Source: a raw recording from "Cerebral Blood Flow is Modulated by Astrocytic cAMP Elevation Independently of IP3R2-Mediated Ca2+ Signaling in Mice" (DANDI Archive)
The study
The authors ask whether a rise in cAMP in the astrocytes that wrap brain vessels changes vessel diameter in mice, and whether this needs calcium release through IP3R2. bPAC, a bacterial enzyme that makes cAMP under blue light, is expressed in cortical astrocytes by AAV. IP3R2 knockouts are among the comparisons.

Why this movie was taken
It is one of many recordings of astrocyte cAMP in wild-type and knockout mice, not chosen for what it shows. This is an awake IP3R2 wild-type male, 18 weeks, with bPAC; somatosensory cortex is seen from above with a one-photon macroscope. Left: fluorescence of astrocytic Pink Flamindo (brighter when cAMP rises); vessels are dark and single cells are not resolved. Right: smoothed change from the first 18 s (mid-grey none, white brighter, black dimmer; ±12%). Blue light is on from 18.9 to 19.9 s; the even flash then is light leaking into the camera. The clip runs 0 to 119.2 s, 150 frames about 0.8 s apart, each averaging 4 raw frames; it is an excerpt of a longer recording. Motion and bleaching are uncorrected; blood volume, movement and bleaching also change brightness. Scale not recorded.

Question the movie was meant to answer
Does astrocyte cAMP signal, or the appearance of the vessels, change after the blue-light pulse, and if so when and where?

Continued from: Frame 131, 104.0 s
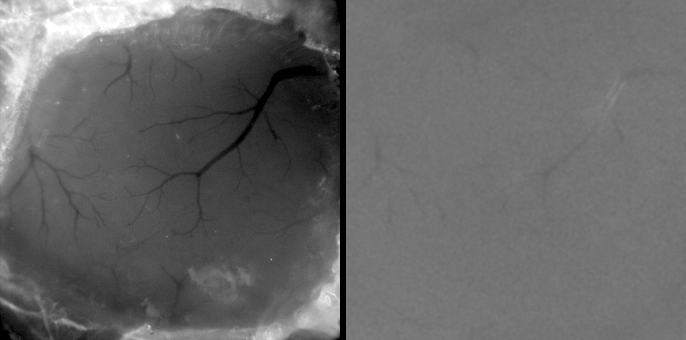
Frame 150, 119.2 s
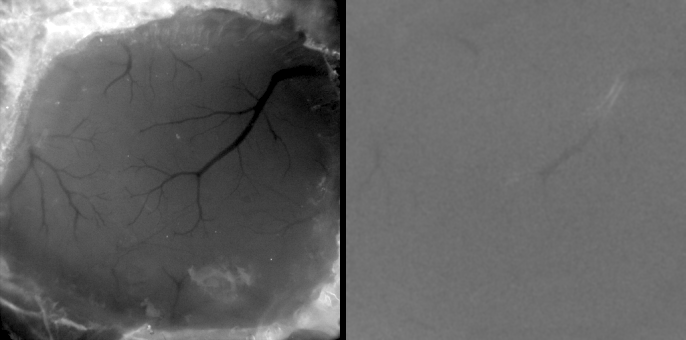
Astrocyte cAMP stays close to rest to the end of the clip, almost 100 s after the pulse: the tissue remains evenly just below baseline, probably through bleaching, and the original response centre never reappears.

The vessels keep swinging. The dark trace in the left tree and lower trunk largely lifts by 106.4 s and the trunk brightens briefly at 107.2 s, after which the lower trunk is mostly a little darker than its surroundings. At 116.0 s the brain shifts slightly sideways, with a glow near the trunk's outer end. The trunk, its side branch, the lower-fork branch and an uppermost vessel then brighten together at 116.8 to 117.6 s, and by 119.2 s the lower trunk is darker than baseline. Movement followed by loss and return of blood would fit. Slower changes lie beneath: the lower trunk is now about 3% wider than before the light, which fits its darkening, and the branch beyond the lower fork, where a short bright segment persists, about 7% narrower. Both are too small to see. The upper trunk's paired streaks also remain, but they preceded the light.

Overall, the movie supports a bPAC-driven cAMP rise lasting roughly a minute, strongest between the two vessel trees, but establishes no change in vessel diameter caused by it. Without the knockout comparison, it cannot test IP3R2's role.

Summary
Astrocytes make cAMP through cyclases and clear it through phosphodiesterases, and their endfeet contact the vessels whose tone it might affect. At rest, to 18.4 s, Pink Flamindo reported no regional cAMP change, while the vessels showed brief spontaneous swings. The blue pulse (18.9 to 19.9 s) should have activated bPAC, but stray light hid the first response. Afterwards the cortex stayed bright and rose slightly further in the dark, from 9.7% above baseline at 20.8 s to 11.5% at 27.2 s at its peak, as expected from bPAC, whose activity decays with a time constant of about 10 s (PMC8522238). The signal peaked between the left vessel tree and the lower trunk branches, held until about 28 s, then declined without spreading. It fell to half by about 60 s there and about 50 s in the upper cortex, was weak at 70.4 s and lost its last local contrast after 82.4 s, probably through phosphodiesterase clearance. The margin outside the cortex also dimmed, so bleaching and blood contributed and this is not a pure clearance rate. Vessel swings continued to the end, several just after slight movements of the brain.

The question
The movie answers this partly. Astrocyte cAMP probably rises with the pulse: the signal persists and grows slightly in the dark, stays highest between the two vessel trees through 49.6 s, and is nearly gone by 70.4 to 82.4 s. The flash at 19.2 to 20.0 s hides its onset, and without a control lacking bPAC, an effect of blue light on the sensor is not fully excluded, though photoactivation of related sensors lasts under a second (PMC11095934). Vessel brightness changes repeatedly, but similar swings occur before the light (15.2 s), and later ones (48.8, 85.6, 100.8 s) have no consistent delay from it. No width change is visible. Measured more finely, the lower trunk narrows by 3 to 4% between about 40 and 90 s, then ends about 3% wider than before the light. This is too late, small and unreplicated within the movie to attribute to bPAC. The upper trunk is too dark in its centre to measure. One wild-type recording cannot test IP3R2.

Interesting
First, the cAMP signal stays where it was strongest and shrinks toward that centre. Astrocytes may keep the second messenger local despite their gap junctions, but uneven light or expression could set this pattern. Confidence is moderate that it does not travel, low about why. Illuminating a small spot, with and without gap-junction block, would test it.

Second, slight sideways shifts of the brain at 24.8, 45.6, 84.8, 100.0 and 116.0 s are each followed within about 2 s by brighter vessels, which then fade and, in four of the five cases, turn darker than the tissue about 4 s after the shift. Movement and the blood response it evokes probably produce this sequence; the swings at 15.2, 74.4 and 78.4 s had no such shift. Confidence in the sequence is high, in the balance of light and blood low. Body and pupil tracking with haemoglobin-sensitive reflectance imaging would separate these.

Third, the lower trunk narrows slowly while cAMP falls and rewidens after it has returned to rest. Slow vasomotion or venous filling could do this as well as a delayed effect of astrocyte cAMP. Confidence is moderate in the change, low in its cause. Diameter measurement with a dye in the plasma, with sham pulses, would decide.

